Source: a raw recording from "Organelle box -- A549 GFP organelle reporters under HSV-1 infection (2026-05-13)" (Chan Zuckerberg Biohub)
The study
Live A549 human lung adenocarcinoma cells, each well carrying one GFP-tagged organelle marker, are left uninfected or infected with mCherry-tagged herpes simplex virus 1 (HSV-1) at MOI 3, and imaged on a spinning-disk confocal every 3 hours.

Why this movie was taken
It is one of 16 infected fields with this marker (well C4); 9 uninfected fields are in well D4. The collection pairs organelle reporters with infection; nobody chose this field for what it shows. Top left: GFP-tagged EEA1, a marker for early endosomes, as the archive's maximum projection, which may not span the cells' whole depth. Top right: label-free phase reconstructed from brightfield, one plane. Bottom left: the virus's mCherry, which fills infected cells, one plane. Bottom right: Hoechst (DNA), one plane. There are only 8 frames, at 0 to 21 h after virus was added; 0.352 µm per pixel. Cells can move, divide or detach unseen between frames. Fluorescence is shown at fixed contrast with gamma 0.7, and the brightest parts can saturate. Bleaching, drift and focus are not corrected. Fields of one well may overlap and are not independent replicates.

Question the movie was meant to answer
Do the EEA1 signal, cell shape, nuclei and viral mCherry change over 21 h after virus is added, and if so, when and in which cells?

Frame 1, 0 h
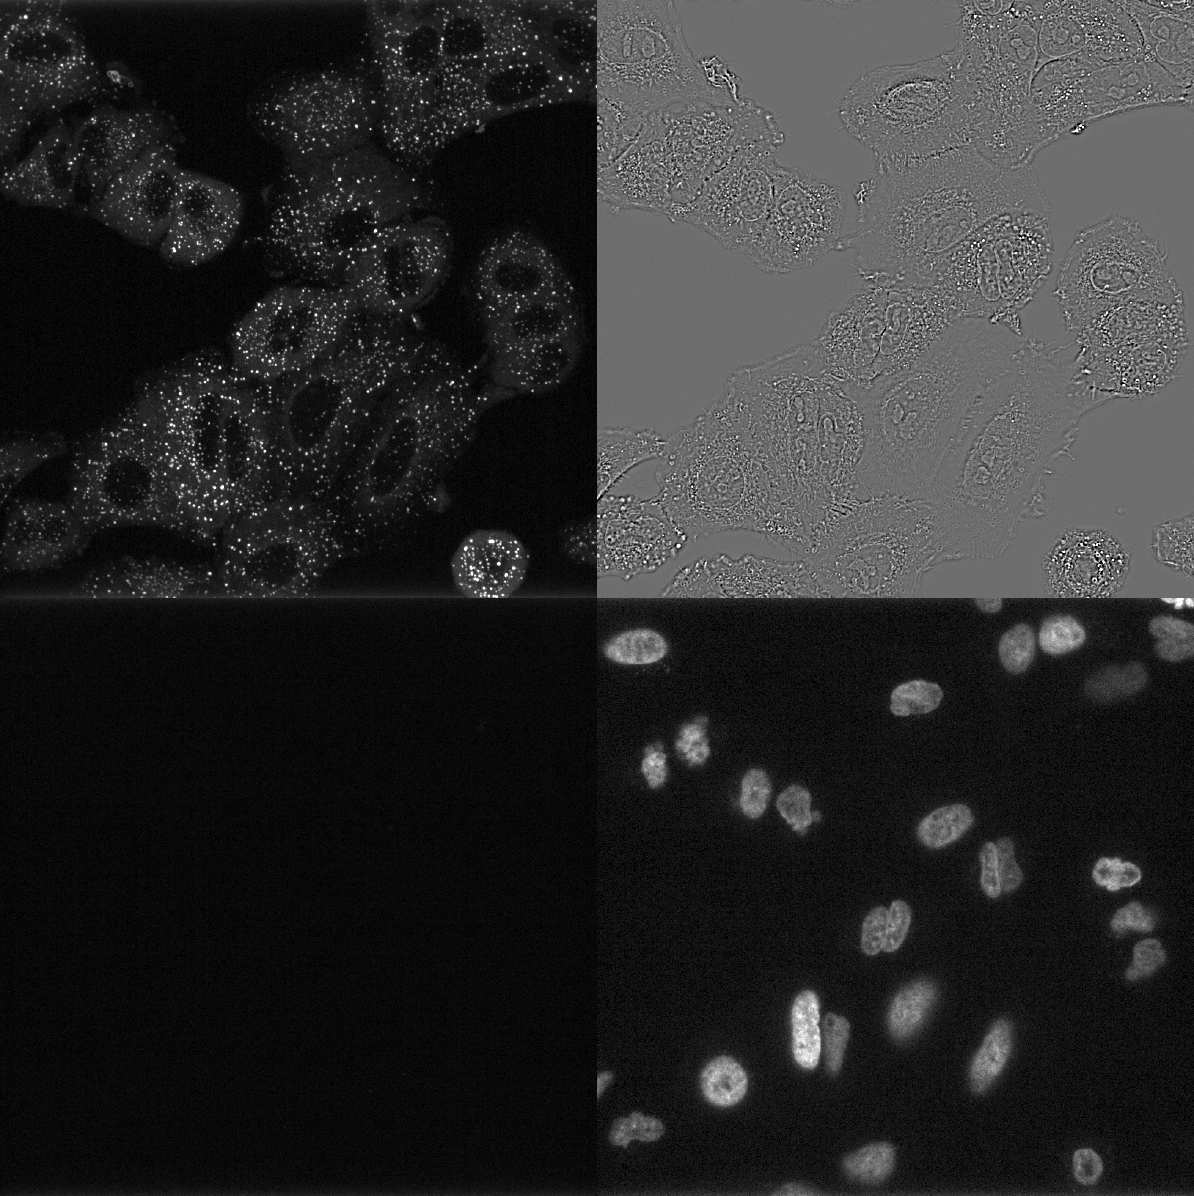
These A549 lung epithelial cells are sorting endocytosed cargo at time zero, with no sign yet of viral gene expression. EEA1 is a long tether that cycles between the cytosol and early endosomes, where Rab5-GTP and the lipid PI3P recruit it to capture incoming vesicles for fusion. Both pools are visible: discrete puncta scattered through the cytoplasm over a dim diffuse haze, with nuclei excluded. Puncta number and haze differ between neighbours, probably through reporter level and cell thickness.

From other work, HSV-1 enters by fusing at the plasma membrane or from endocytic vesicles, and its capsids travel along microtubules to the nucleus, where viral DNA is transcribed and replicated. The mCherry should therefore appear only after infected cells make it, and its absence here does not show which cells have taken up virus. The experiment asks whether infection then alters endosomes, nuclei and adhesion.

The cells form flat, spread islands with intact contacts and bare substrate between them. Most nuclei are smooth ovals, but several are lobed or knobbly, and one isolated cell is already round with large, bright EEA1 puncta. Such features exist before infection could plausibly have caused them, so later rounding or nuclear distortion must be judged against this baseline.

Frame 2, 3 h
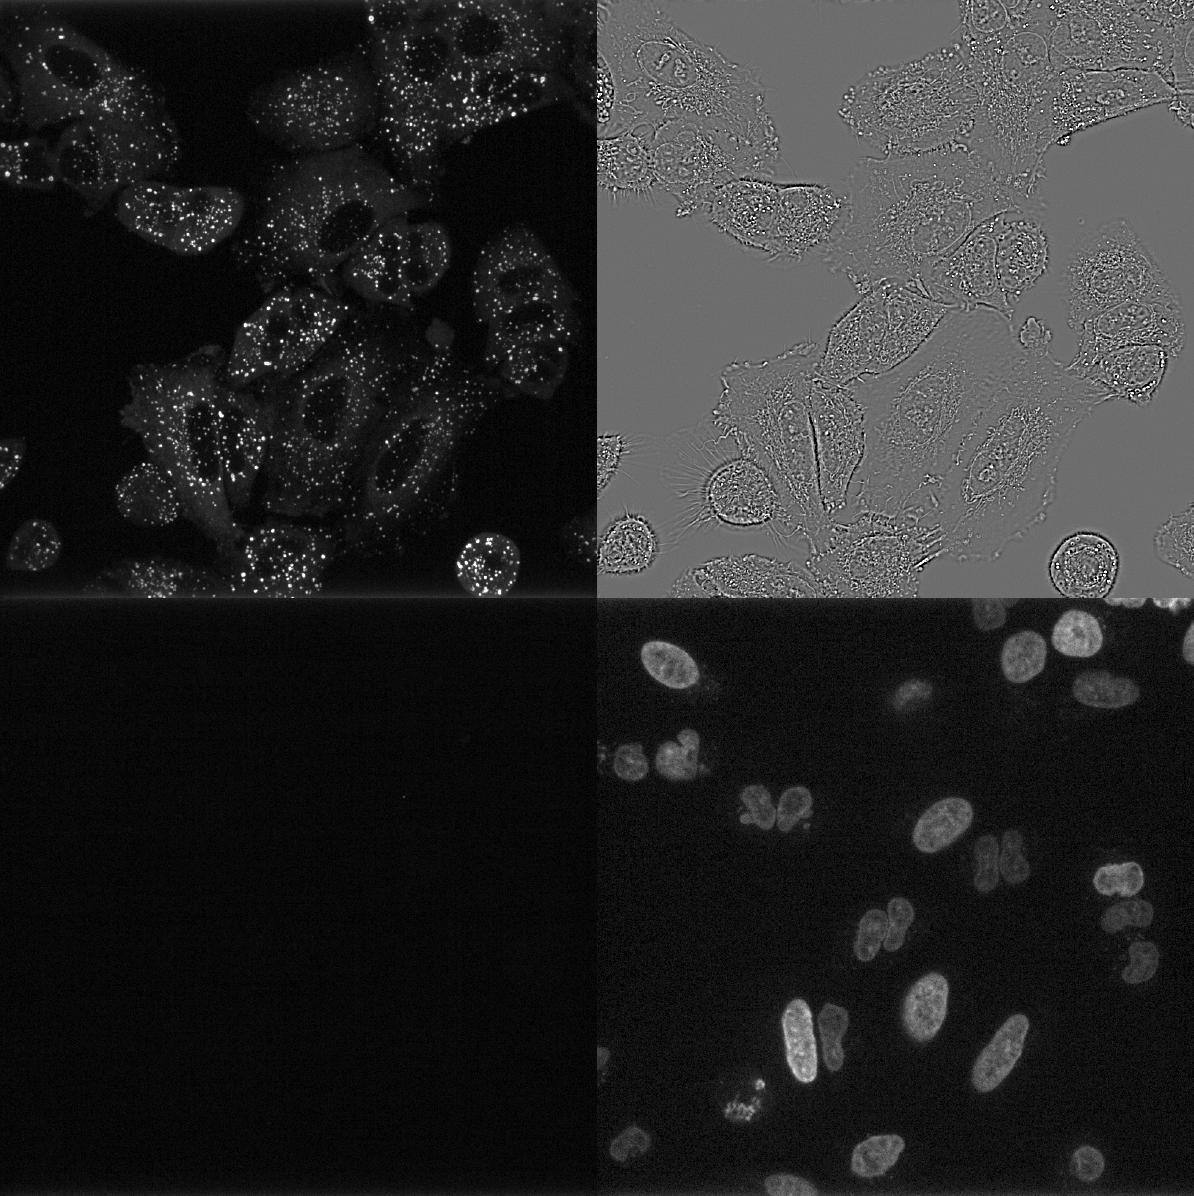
Several cells are contracting and loosening their neighbour contacts, while viral mCherry remains undetectable. At the lower left, two cells have rounded up, and a pair farther up has become compact. Others stay flat, and the upper-left cell is well spread, so this is not uniform detachment. Early infection, motility or stress could explain the retraction; the mCherry cannot yet decide, since it lags entry.

One rounded cell is probably entering mitosis: its smooth round nucleus has given way to irregular condensed clumps, and retraction fibres still anchor it to the substrate. Early death is possible. The other has an intact, lobed nucleus, so its rounding needs another cause.

EEA1 puncta look larger and brighter in many compact cells, while flat cells keep more small ones. Early endosomes may be fusing or clustering, but thicker cells also stack puncta in projection. EEA1 clearly remains membrane-bound. Other nuclei keep their oval or lobed forms, without marginated chromatin that would suggest replication compartments.

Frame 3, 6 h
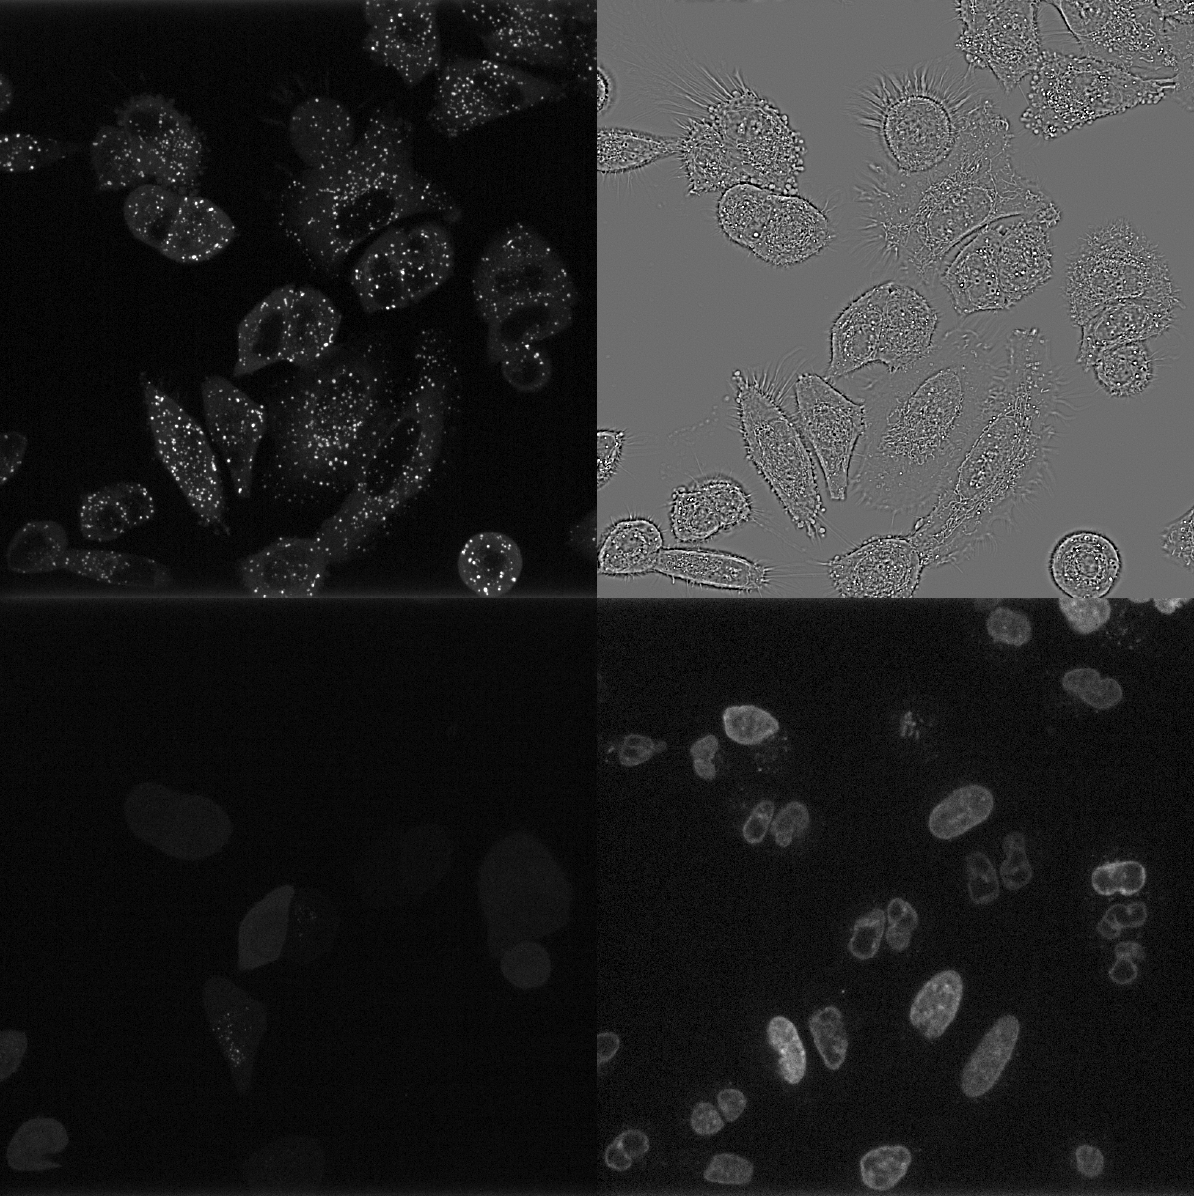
Infected cells have switched on viral gene expression: mCherry now fills the compact upper-left pair, one centre-left cell, the right-hand cluster and a lower-left round cell, and it is fainter elsewhere. Their nuclei changed over the same interval, with Hoechst hollowing to a rim and internal strands. In other HSV-1 infections, growing replication compartments push host chromatin outward [PMC6832731], which probably explains this. Large oval nuclei in flat, mCherry-negative cells keep their textured chromatin, so infection is advancing asynchronously.

In two weaker expressers, the tapered lower cell and the centre-left cell's partner, mCherry also gathers into small foci, most of them within the nuclear outline. They could be viral assemblies or aggregates of the tagged product.

Many of the expressing cells were already compact at 3 h, but shape alone does not identify infection: the upper-left spread cell and a neighbour of the tapered cell also retracted without detectable mCherry. EEA1 remains punctate in expressing cells, so early endosomes persist.

The 3 h mitosis reading gains support: two small nuclei now occupy that compact lower-left cell. Another cell, upper centre, has rounded on retraction fibres with clumped chromosomes, probably entering mitosis.

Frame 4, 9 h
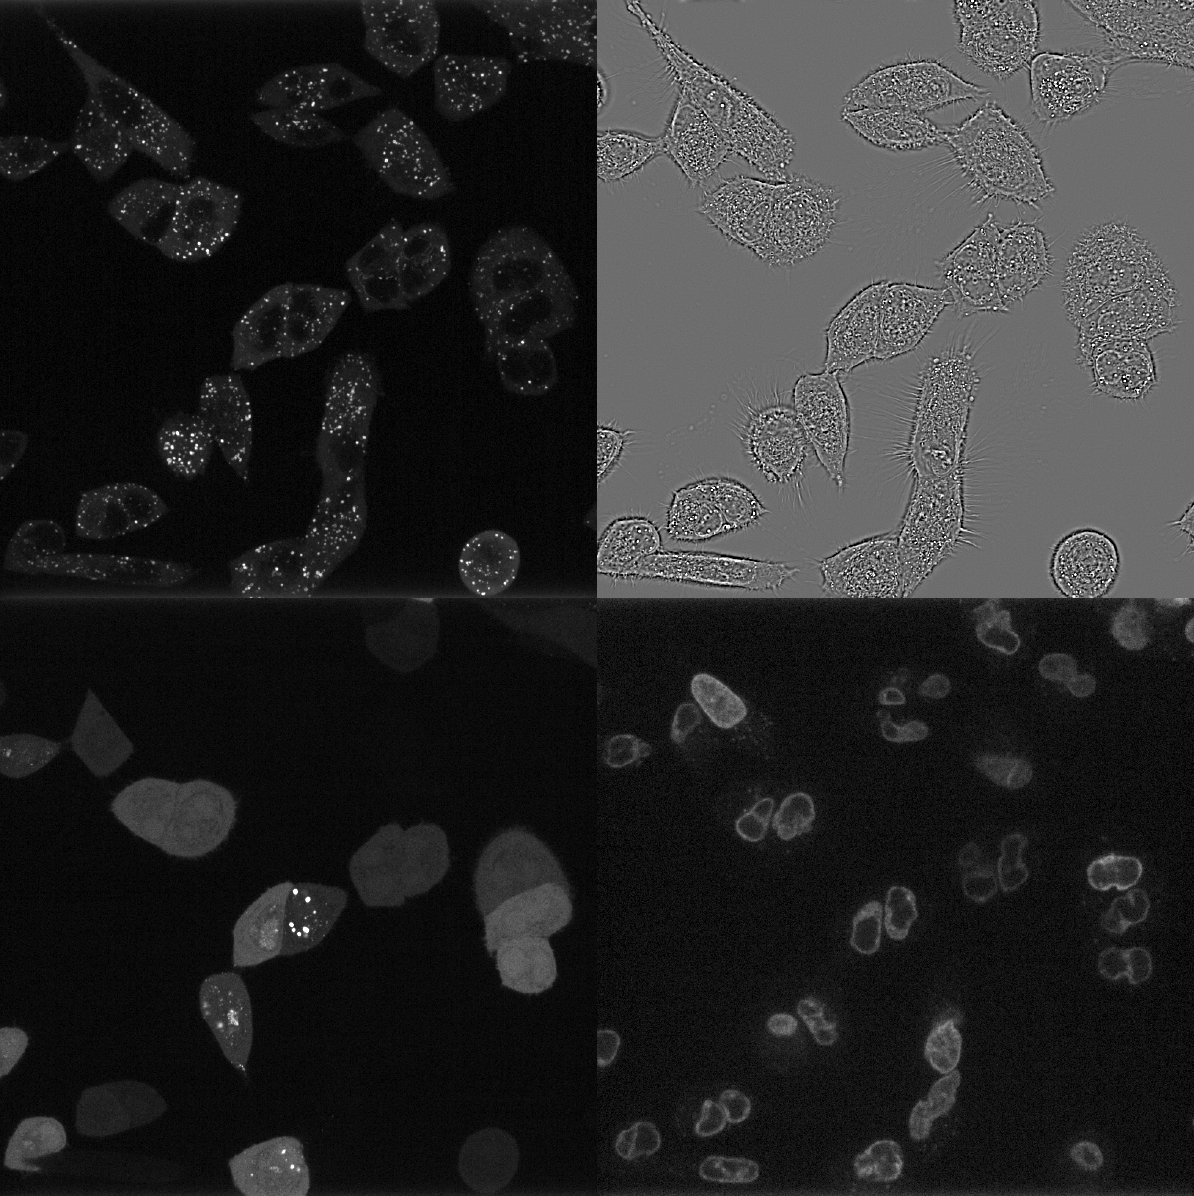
Viral gene expression has strengthened and spread to more cells: mCherry rises in the cells that already expressed it and appears in others, including a diamond-shaped cell at upper left and the lower-left compact cell, whose paired nuclei have now hollowed. In the right-hand cell of the central pair the foci have grown and lie inside the hollowed nucleus, many along its margin; its partner instead shows mCherry filling the nuclear hollow, probably a replication compartment. The tapered cell's foci lie both inside and beside its nucleus, and the cell at the lower edge has a few. Elsewhere, some fluorescent tags on an HSV-1 capsid protein aggregate in the nucleus [PMC3432071], but which product is tagged here is unknown.

Contraction reaches cells with little or no mCherry. The two large flat lower-centre cells have pulled into a narrow column on retraction fibres, their smooth oval nuclei now narrower and irregular, and the flat upper-centre cell has drawn into an oval with a folded nucleus. Uninfected fields show no such general retraction, which favours early infection below detection over imaging stress. A spindle-shaped neighbour has rounded around a small, dense nucleus with crowded EEA1 puncta, possibly an early sign of death.

The upper-centre mitotic cell has probably divided. Two cells lie there with several small, unequal nuclear bodies, suggesting faulty segregation or nuclear reassembly. EEA1 puncta persist even in strong expressers, but puncta per cell area are about a third below their 0 h level, so endosomes are already losing marker.

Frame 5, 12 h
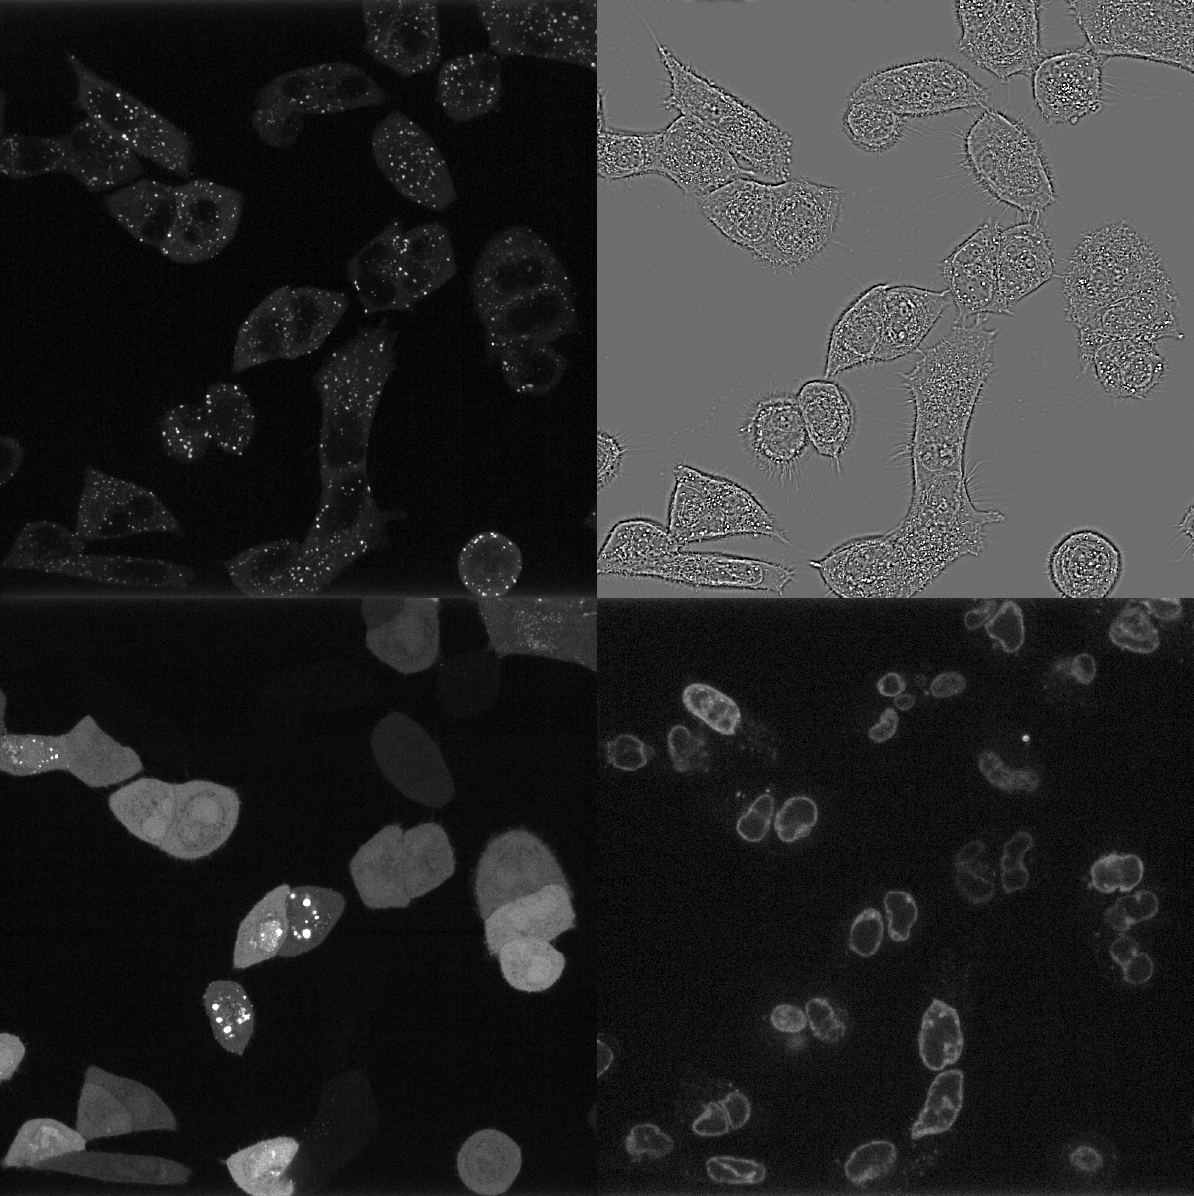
Viral gene expression is reaching a second wave of cells while the first wave goes deeper into infection. mCherry has risen in the round lower-right cell and the elongated lower-left cell, and is newly faint in the oval upper-centre cell. In the first-expressing upper-left pair, it now brightens rounded areas inside the hollowed nuclei, probably replication compartments. Foci in the tapered cell below the central pair have become fewer and larger as it rounded, consistent with coalescence or continued aggregation.

The lower-centre column has partly respread with broader edges, so its 9 h contraction was reversible. Its nuclei have enlarged and their chromatin has gathered into rims and clumps, with mCherry faint in the lower cell and only a trace in the upper. The upper-left spindle cell's nucleus is also opening into dark patches with barely a trace of mCherry. The oval cell shows the reverse: mCherry is plain, but its folded nucleus has no clear rim. Chromatin reorganisation and the reporter are therefore not locked in one order, at least at this sampling.

EEA1 puncta are dimmer in several expressing cells, including the central pair. Uninfected fields keep their puncta number and brightness over the same exposures, so bleaching is an unlikely cause; tether loss or dispersal fits better. The small, dense-nucleus cell remains attached, so its death is unconfirmed.

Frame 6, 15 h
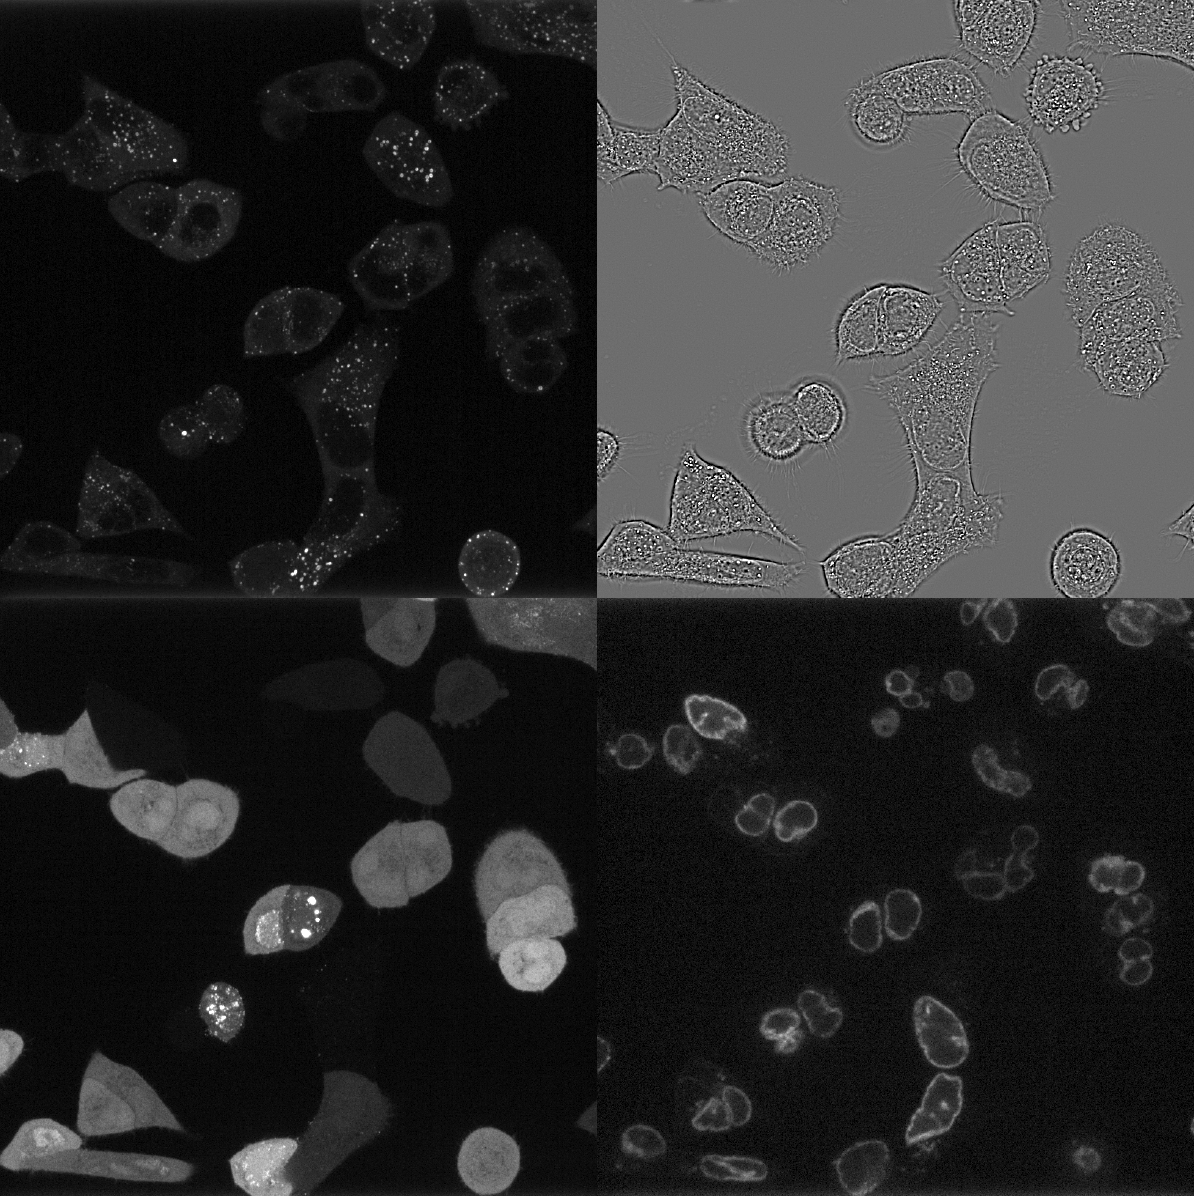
Viral expression is rising in cells whose chromatin had begun to reorganise while the reporter was still faint. mCherry has nearly quadrupled above background in the lower cell of the lower-centre column, which was already faint at 12 h, and the upper-left spindle cell is now clearly, if weakly, positive as its nuclear rim sharpens. Sampling every 3 h does not separate the two events in these cells. Both remain spread, the spindle cell having broadened, so contraction is not a uniform step of infection.

The small, dense-nucleus cell's chromatin has opened into a bright rim with clumps and a trace of mCherry has appeared, which weakens the 9 h death reading and suggests infection instead. The upper-right round cell, now expressing more strongly, has blunt surface blebs and a hollowed, divided nucleus; cortical contraction or early death could explain these.

EEA1 diverges between cells: puncta are sparser and dimmer in the upper-left pair but fewer and brighter in the oval cell, and large and bright at the base of the column. Uniform bleaching cannot explain this; endosome fusion or clustering, then tether loss, might. In other HSV-1 infections early endosomes gather beside the nucleus in mid-infection and later disperse [PMC7948757]. The tapered cell's mCherry foci remain large and about as numerous as before, so the assemblies or aggregates are stable over this interval.

